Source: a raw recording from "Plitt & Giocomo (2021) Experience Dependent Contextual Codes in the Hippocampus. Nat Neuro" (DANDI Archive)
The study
Head-fixed mice ran virtual linear tracks whose appearance was blended between two extremes (morph 0 and 1) during two-photon imaging of hippocampal CA1 through an implanted cannula. It asks how prior experience shapes CA1 coding of position and context.

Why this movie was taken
It is one of many sessions across mice with different training; nobody chose it for what it shows, so it may be uneventful. Awake male mouse F1 (CaMKII-cre hemizygous) is in the frequent morph group, which saw all morphs equally often. GCaMP6f (AAV1-CAG-FLEX) in excitatory neurons of the pyramidal layer brightens as calcium rises. Left: fluorescence. Right: same field, rise above each pixel's clip median divided by local noise; fine speckle is noise. 140 frames, 0 to 44.95 s, about 0.32 s apart, each averaging 5 raw frames, with 2x2 binning, rigid alignment and smoothing over neighbouring frames, so fast events are blurred. Scale not recorded; view may be rotated or mirrored. Laps: 2.8-20.7 s (morph 0.25), 23.9-40.7 s (0.5), 43.5 s to past the end (0.75). Rewards: 12.9 and 30.5 s. Licking: 8.4-16.4 and 29.0-34.4 s. Mean speed falls to 1-2 cm/s at about 14-16 and 30-34 s.

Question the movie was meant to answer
Which cells become active, and when, relative to track position, track appearance, running and reward?

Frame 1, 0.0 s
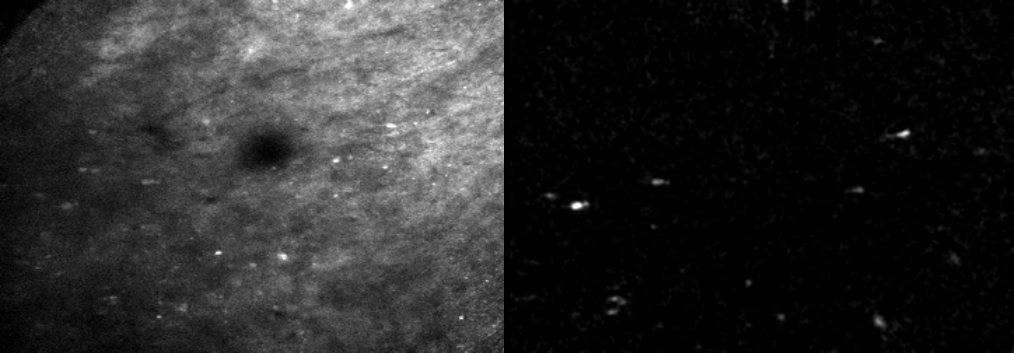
CA1 pyramidal neurons are packed in a thin sheet, receiving input from CA3 and entorhinal cortex, with local interneurons restraining their firing. As a mouse runs, different place cells fire at different track positions, so the active subset signals location; changes in which cells fire, or where, can also signal context. Each burst admits calcium through voltage-gated channels, and GCaMP6f brightens, then fades over several hundred milliseconds, outlasting the spikes. The blended tracks probe whether this map shifts with appearance, in a mouse that has met all morphs equally often.

The mouse is now between laps, 2.8 s before the morph 0.25 track begins, and the population is sparsely active. Only about ten small spots rise above their own medians, the strongest left of the dark gap, with weaker ones scattered across the field. Some may be somata and others short stretches of process; the calcium could also be left from spikes before the clip. Several steadily bright spots in the raw image show no matching rise, so they probably reflect high resting signal or heavy expression rather than current firing. Diffuse neuropil and out-of-focus label supply the haze, and the dark gap is probably an unlabelled blood vessel. No link to position or reward can be drawn yet.

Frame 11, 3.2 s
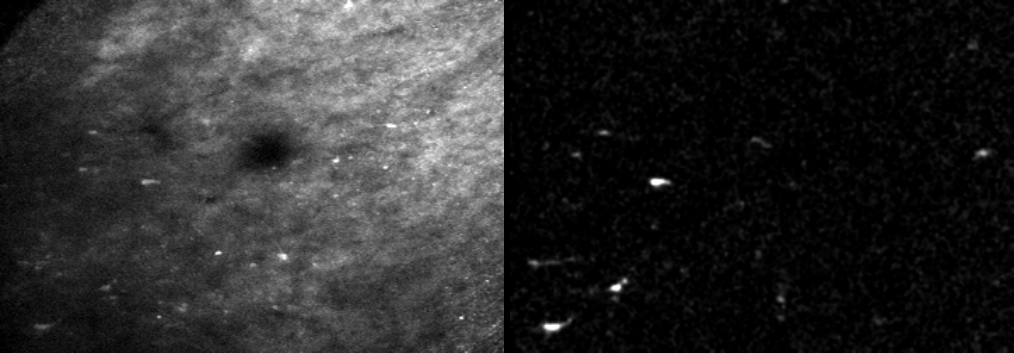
Different pyramidal cells take over from one another as the mouse passes from the between-lap period into the morph 0.25 track. The cell far left of the dark gap stays bright to about 1.6 s, then fades. That is too long for leftover GCaMP6f decay alone, so it was probably still firing. A cell nearer the gap climbs over the first second and remains bright at 3.2 s, which suggests repeated bursts. In a lower-left cluster, three adjacent spots peak in turn, but CA1 neighbours generally need not share or order their firing fields, so this may be chance. A slight focus shift is less likely, since nearby cells hold their positions.

A new cell near the lower-left edge, with a tapering process, appears by 2.3 s and strengthens by 3.2 s. Its rise precedes lap onset at 2.8 s, so track entry probably did not start it, though it could have boosted it. A thin streak at 3.2 s is probably a dendrite. Whether any of these cells is tuned to position needs later laps.

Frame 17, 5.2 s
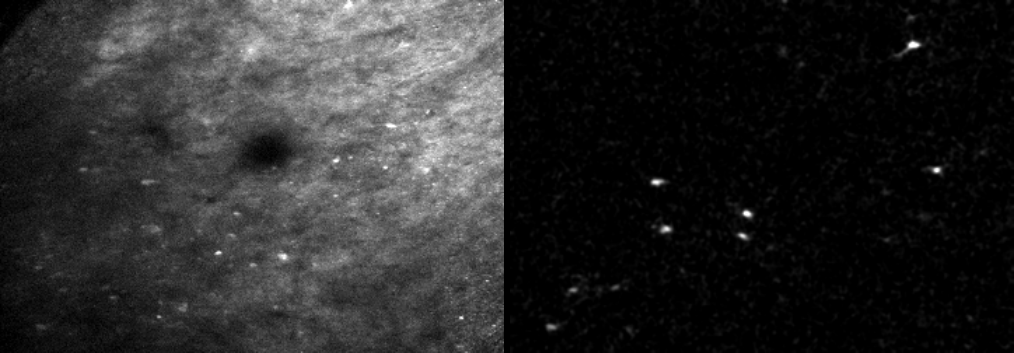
The active set turns over again early in the morph 0.25 lap, before any licking, as one group of pyramidal cells falls quiet and another starts firing. The lower-left edge cell and its neighbours in the cluster dim steadily from about 3.9 s. The long-active cell beside the dark gap holds until about 4.5 s and then wanes; it has been active since before the lap, so a narrow field on this track would not explain its whole response.

A cell below the gap rises from 3.6 to 3.9 s and is already fading when its close neighbour brightens. That neighbour, a cell further left, one at right and one at upper right with a short process, probably a dendrite, all rise between 4.5 and 5.2 s. The staggered handover is what successive place fields would produce, though shared input could have recruited the last four together. The surrounding neuropil stays steady, arguing against a field-wide surge. One pass cannot separate position from elapsed time or running.

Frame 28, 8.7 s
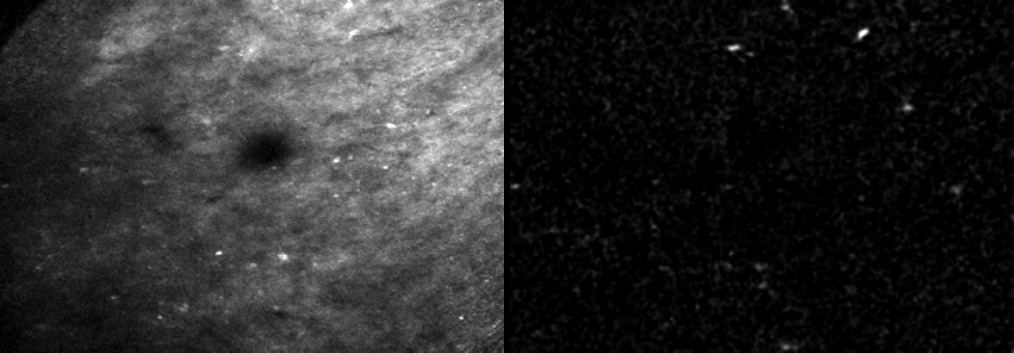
The active set turns over twice more along the morph 0.25 track, with a lull between. By 5.8 s two cells, one up and one down the right half of the field, brighten as the upper-right cell wanes. A lower-left cell also flares, but it lies clear of the cluster that was active at lap entry, so it is a new recruit. Nearly all have faded by 6.5 s, about what GCaMP6f decay predicts once bursting stops.

By 7.1 s a fresh group is firing: an upper cell with a short bent process, a right-hand cell with a long thin process, probably a dendrite, and a lower-right cell. They are dim by 8.1 s, when a compact cell below the gap peaks. Such brief turns fit successive place fields. As the upper cell fades, a second profile just beneath it brightens, a separate neighbour rather than its dendrite. A cell at the top edge, with a long curved process, glows faintly from 7.4 s.

At 8.7 s another upper cell is bright. Licking begins at 8.4 s, so anticipation of reward could contribute, but position is confounded. The neuropil has brightened by a few percent, which strengthens the speckle and makes weaker spots doubtful.

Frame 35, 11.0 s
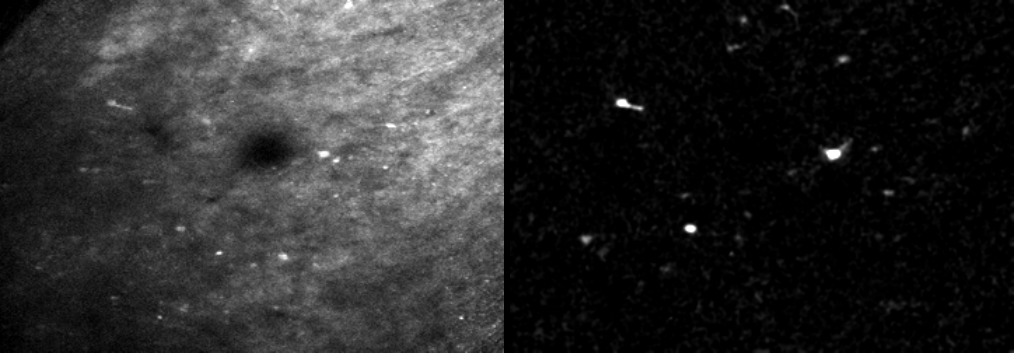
Pyramidal cell activity passes through another sequence and then recruits three strong responders while the mouse licks, about two seconds before reward. The two upper cells active at 8.7 s stay bright to about 10.3 s, so they were probably still bursting, and then fade. A top-right cell meanwhile peaks near 9.4 s and falls. Two lower-left cells rise together near 9.1 s; one peaks at about 9.7 s and the other at 10.0 s, and the second lasts a second longer, so they overlap more than they hand over. The first is the cell that flared at 5.8 s, about 150 cm earlier on the track, so one narrow field does not describe it.

A cell left of the dark gap, with a thin process that is probably a dendrite, another right of the gap and a third below-left of it are faint at 10.3 s and strong by 10.7 s. The right-hand cell gains further by 11.0 s, when a process also brightens, as expected if bursts drive calcium into its dendrites.

Reward at 12.9 s cannot have triggered them. Their near-simultaneous onset could reflect overlapping place fields or reward anticipation; licking alone is less likely, having begun two seconds earlier.

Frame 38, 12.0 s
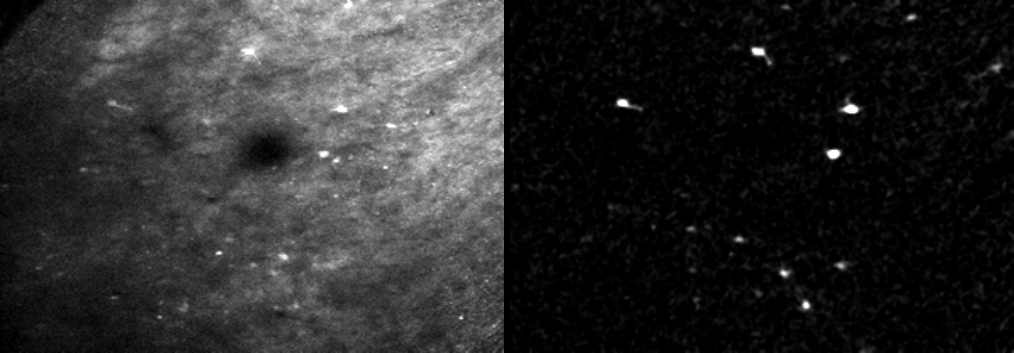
A second wave of pyramidal cells joins in about a second before reward, while the earlier trio splits up. An upper cell and one above the cell right of the gap are faint at 11.3 s, strong by 11.6 s and still bright at 12.0 s, each with a short process that is probably a dendrite. Because neighbouring frames are blended, their burst onsets may be sharper than this. Two lower cells start by 11.6 s and strengthen, with weaker ones nearby.

Of the trio, the cell below-left of the gap fades steadily, while the other two persist, probably still bursting. The process on the cell right of the gap dims although its soma stays bright; thin dendrites generally clear calcium faster, though display saturation could hide a somatic decline.

These differing durations and the later recruits argue against one shared anticipatory signal and fit overlapping fields of different widths. Some cells may still be reward-related, since position and approach to reward coincide here.

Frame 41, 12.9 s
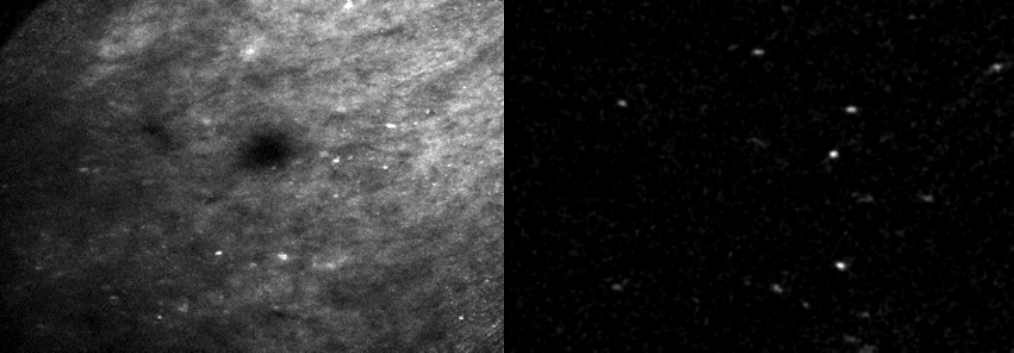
The strong responders fall quiet together as the mouse reaches reward, and because they decline before delivery at 12.9 s, reward cannot have silenced them. The upper cell, the left-hand cell and the pair right of the dark gap lose their processes by about 12.3-12.6 s, then their somata dim. That course fits GCaMP6f decay after bursting stopped near 12.0 s, with calcium clearing sooner from thin dendrites. The lower cell of the pair remains brightest, perhaps because it started higher or burst a little longer. Two lower cells also fade.

A neighbouring lower cell does the opposite, rising between 12.0 and 12.3 s and staying bright at 12.9 s. General inhibition is therefore unlikely to be the whole explanation. The mouse may be leaving several overlapping fields as it enters another, although slowing could also reduce place-cell firing. At 12.9 s a few faint spots, including two at right, are too weak to call reward responses.

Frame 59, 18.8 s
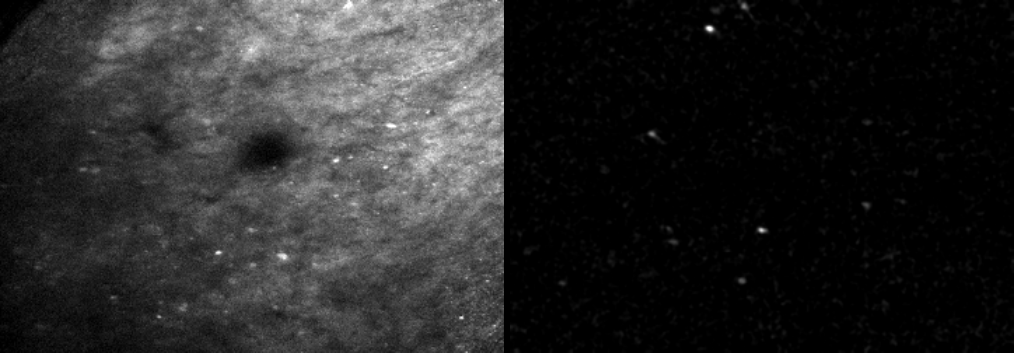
The active set changes slowly while the mouse nearly stands still. As it slows after reward, three pyramidal cells keep responding for seconds: the lower cell already bright before reward, a right-hand cell up by 13.3-13.9 s, and one at the dark gap's edge that peaks near 14.6 s with a process, probably a dendrite. The first two are still visible at 16.8 s, too long for GCaMP6f decay without further bursts. Lingering inside their place fields would explain this, but reward consumption or licking could too. The shared dip at 15.8 s also affects the neuropil, so it need not be a pause in firing.

Other cells are briefer: one left of the gap is bright at 13.9 s, and a lower-left cell lights a long process until 14.9 s. The lower-left edge cell and a cluster member, both strongly active at lap entry, respond again more weakly between about 13.3 and 15.5 s, so neither fires at a single track position.

As licking ends at 16.4 s and running recovers, turnover resumes. A lower pair and a right-hand cell are bright at 17.8 s, then an upper cell and one below the gap at 18.8 s. The timing favours position or running over elapsed time.

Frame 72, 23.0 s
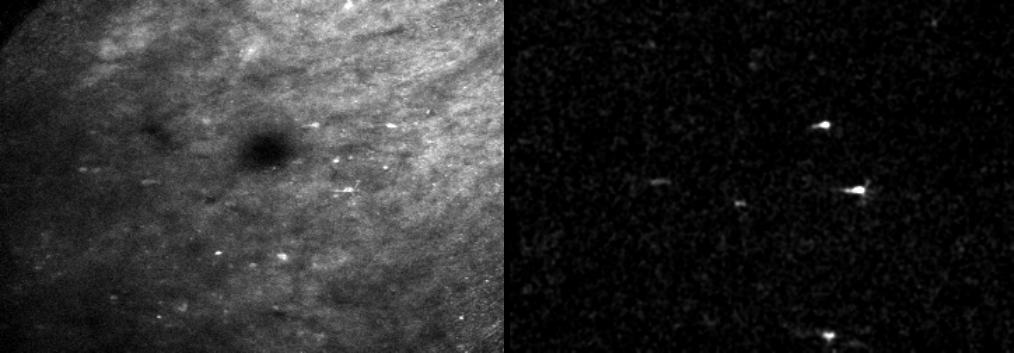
The CA1 sequence runs to the end of the morph 0.25 lap, falls nearly quiet, then restarts between laps. By 19.4 s, as the previous upper cell fades, an upper-right cell, one below-left of the dark gap and a lower cell are bright. The upper-right and lower cells hold to 20.0 s. As the lap ends at 20.7 s, these have dimmed or vanished, and cells just above and below the gap appear, then disappear by 21.7 s. That brief turn and lull fit loss of the track inputs driving place fields, although a similar lull occurred mid-lap.

By 22.3 s a bottom cell and, faintly, a right-hand cell begin responding. By 23.0 s the right-hand cell is strong, with branches that are probably dendrites, and another above it is bright with a process. The next track starts at 23.9 s, so its appearance cannot have triggered them. Between-lap cues, running or a brief replay-like population burst are possible, though their staggered onset makes a single such burst less likely.

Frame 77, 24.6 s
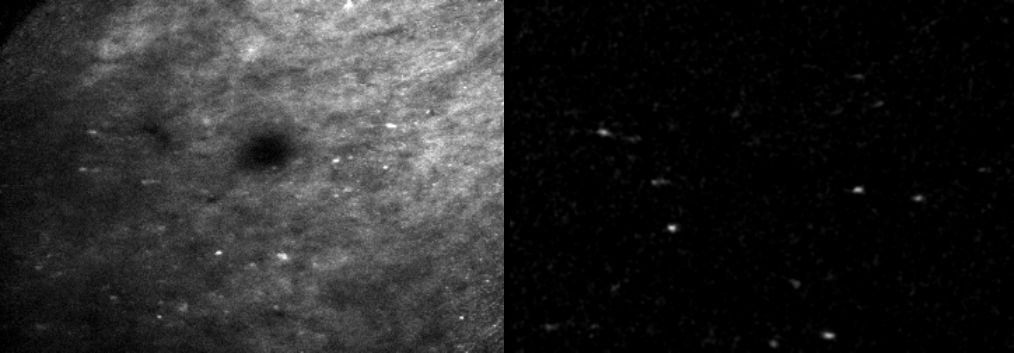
Pyramidal cells hand over again as the mouse enters the morph 0.5 track, and several are cells that also fired around the first lap's entry. The between-lap group fades first. The upper cell is still strong at 23.3 s but nearly gone by 23.9 s, as expected once bursting stops. The right-hand cell peaks near 23.3 s, then loses its fine branches before its soma dims, consistent with faster calcium clearance from thin dendrites. The bottom cell, responding since 22.3 s, declines only slowly and so was probably still bursting.

A left-hand cell with a process strengthens until about 23.6-23.9 s and wanes; it is the long-active cell from the first entry. A weaker cell left of and below the gap, lit at 23.0-23.6 s, also flickered on just before that entry. A neighbour below the left-hand cell is clear by 24.3 s, and a far-left cell and one farther right emerge after entry. The far-left cell also glowed at 2.3-3.9 s, so it too recurs, though it began slightly before that lap.

These repeats suggest that running up to and onto the track is itself represented across morphs. The lower-left edge cell, prominent at the first lap's entry, shows no comparable response, which could reflect morph, trial-to-trial variability or running.

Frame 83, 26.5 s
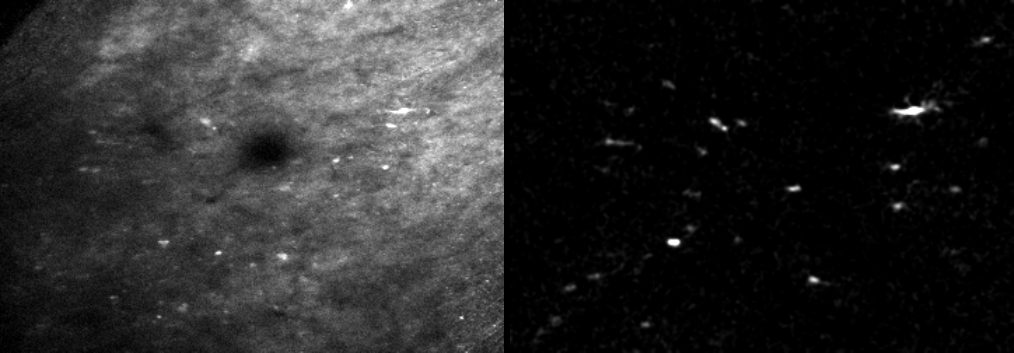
The morph 0.5 sequence moves through two groups of pyramidal cells, the second larger and stronger. Most track-entry cells fade by 25.2 s, as an upper-right cell, a pair of spots near the right edge and a cell below-left of the dark gap take over. The last peaks around 25.2-25.5 s and is nearly gone by 26.5 s.

From 25.9 s, a lower-left cell, a cluster left of the gap and another right-hand cell are active. That right-hand cell climbs steeply to 26.5 s and lights fine branches, probably its dendrites, consistent with intense bursting that drives calcium into the arbor. A beaded line below the lower-left cell may be another dendrite.

Licking has not begun, so it cannot explain this recruitment; overlapping place fields can, though running-related input is possible. The strong cells are not the ones that fired over this stretch on morph 0.25. The cell below-left of the gap instead shares its footprint with one lit briefly at 12.3 s, near 325 cm, whereas it now fires near 65 cm. Such changes could reflect track appearance or ordinary lap-to-lap variability.

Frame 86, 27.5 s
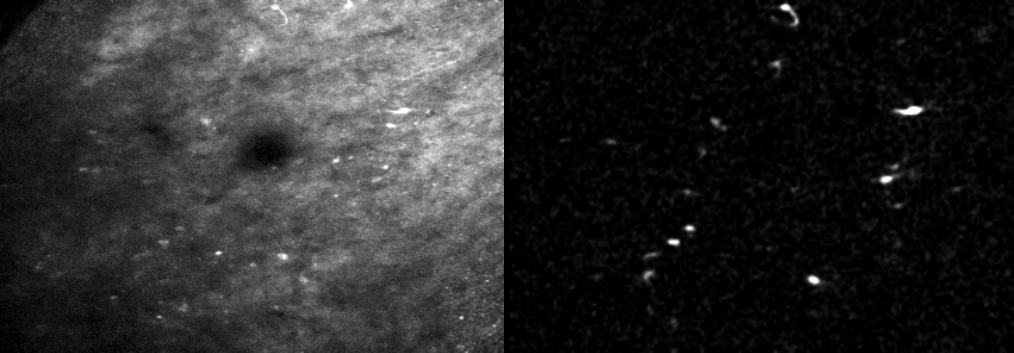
The morph 0.5 sequence hands over again, before licking, and one cell repeats in a roughly similar part of the track on both laps. An upper cell with a long curved process, faint at 26.8 s, is bright by 27.5 s as the mouse passes about 155 cm. The same soma and curved process glowed faintly from 7.4 s on morph 0.25 and peaked near 8.4 s, at about 205 cm. Its field may therefore tolerate the morph change while firing more strongly here, although two laps cannot settle this. It is a different neuron from the short, bent cell at 7.1 s.

The right-hand cell keeps a bright soma while its fine branches fade, so its strongest bursting has probably passed. Below it, two cells peak near 26.8 s and wane as another between them rises, lighting a short process, probably a dendrite. This opposite timing in close neighbours argues against focus shift or shared drive. At lower left a second cell joins its still-bright neighbour; it is the below-left member of the strong trio before the first reward, then active near 290 cm and now near 140 cm. The lower cell also strengthens.

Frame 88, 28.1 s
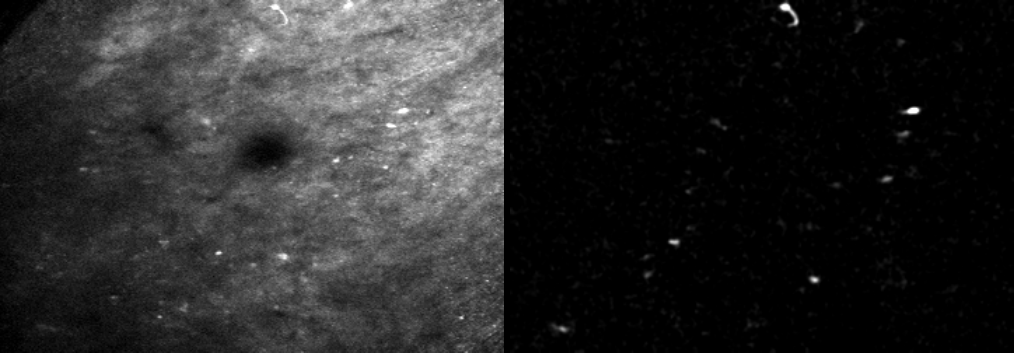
The outgoing group of pyramidal cells winds down about 4 s into the morph 0.5 lap, while the hooked upper cell remains strongly active and few replacements appear. In the lower-left pair, the newer member is already weak by 27.8 s and its neighbour is dimmer by 28.1 s. The lower cell and the middle right-hand cell also decline, roughly as GCaMP6f decay predicts once bursting stops. The speckle weakens too, so the display may exaggerate the shared fall.

The hooked cell keeps both its soma and its curved process bright. Elsewhere thin processes dimmed before somata, so its persistence suggests continued bursting, probably because the mouse is still within its field. The upper right-hand soma also stays bright, but its side process shortens, fitting waning activity.

Two faint newcomers at 28.1 s, one just below that cell and one near the lower-left edge, may begin the next handover. Both precede licking at 29.0 s, although reward anticipation remains possible.

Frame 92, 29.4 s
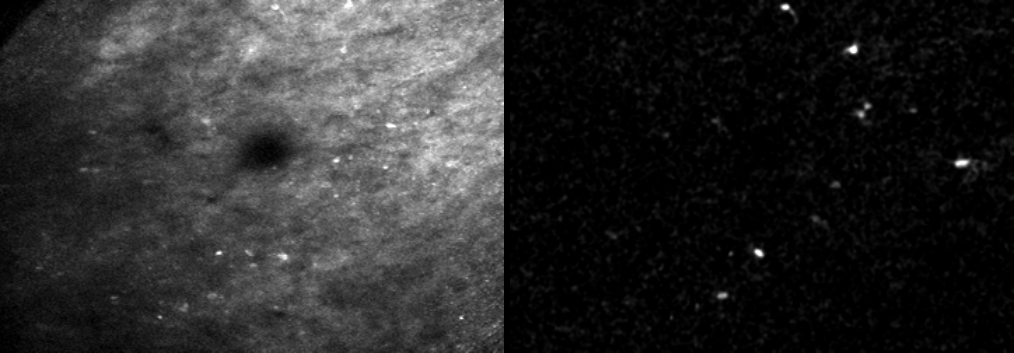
The CA1 sequence passes to a new set of pyramidal cells around the start of licking. The two faint newcomers at 28.1 s did not lead this handover; both fade by about 29.1 s. Instead, one right-hand cell rises at 28.5 s, peaks by 28.8 s and wanes, a brief turn resembling a narrow place field. The hooked cell loses its curved process while its soma stays bright, so its strong bursting has probably ended.

An upper cell and a far-right cell are faint at 28.8 s and strong by 29.4 s, the latter with faint branches that are probably dendrites. Two lower cells appear at 29.1 s, and one becomes much brighter. Licking begins at 29.0 s, and frame blending prevents a firm ordering, so reward anticipation or licking could contribute alongside place fields. Near the upper-right cell, one spot gives way to two just above it while other cells hold position, suggesting separate neighbours rather than focus drift, though they are weak against stronger speckle.

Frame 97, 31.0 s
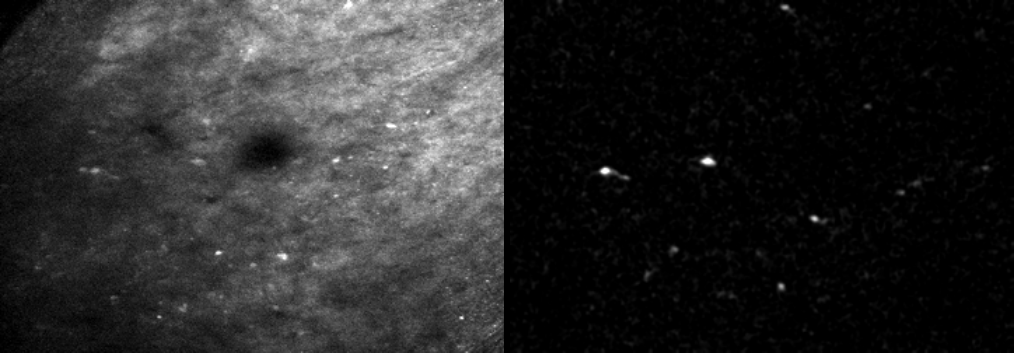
Two waves of pyramidal cells carry CA1 activity through reward as the mouse slows. The first precedes delivery at 30.5 s: a left-hand cell, one below-right of the dark gap and one near the top-right corner rise from about 29.8 s and are strong by 30.1 s, with processes that are probably dendrites. Reward cannot have started them, but place fields, anticipation and licking all could. The corner cell fades quickly, while the left-hand cell stays bright at 31.0 s, probably still bursting.

Within the upper-right pair, one neighbour strengthens as the other wanes, supporting separate cells. The far-right cell, the upper cell and the brighter lower cell fade roughly as GCaMP6f decay predicts.

A cell just left of the gap is faint at 30.4 s and strong by 31.0 s, making it the best reward-linked candidate here. It is not the cell that was bright left of the gap at 13.9 s, but it did glow weakly at 16.2-16.8 s, over three seconds after the first reward. Reward came at about 340 cm on the first lap and 264 cm on this one, so a fixed place cannot explain both responses. A much stronger response here, alongside slowing and licking, still leaves its trigger open.

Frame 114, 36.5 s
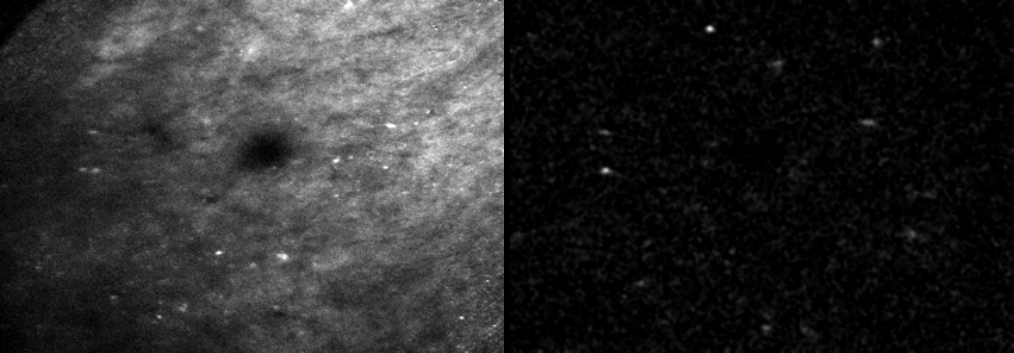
CA1 settles into a small, persistent active set while the mouse nearly stands still after reward, then turnover resumes as licking and the slow period end, much as on the morph 0.25 lap. The cell just left of the dark gap stays strong through 33.6 s and is nearly gone by 35.6 s. A cell at the gap's edge joins by 32.0 s and peaks near 33.6 s with a process. It is the same neuron that peaked about two seconds after the first reward, now near 263 cm rather than 342 cm. Its response therefore follows reward or stopping better than a fixed place.

The left-hand cell's process dims by 33.0 s and returns at 33.6-34.6 s, suggesting renewed bursting. Its soma is still visible at 36.5 s, after licking stops at 34.4 s, so licking alone cannot explain it.

Right-hand cells appear by 34.6 s; by 35.6 s top, bottom and lower-left cells have joined. The top cell is the one that peaked near 18.4 s. It fires 5.1 s after this reward and 5.5 s after the first, but at about 280 cm rather than 385 cm, as the mouse runs off. Most are faint or gone by 36.5 s, as the mouse moves on.

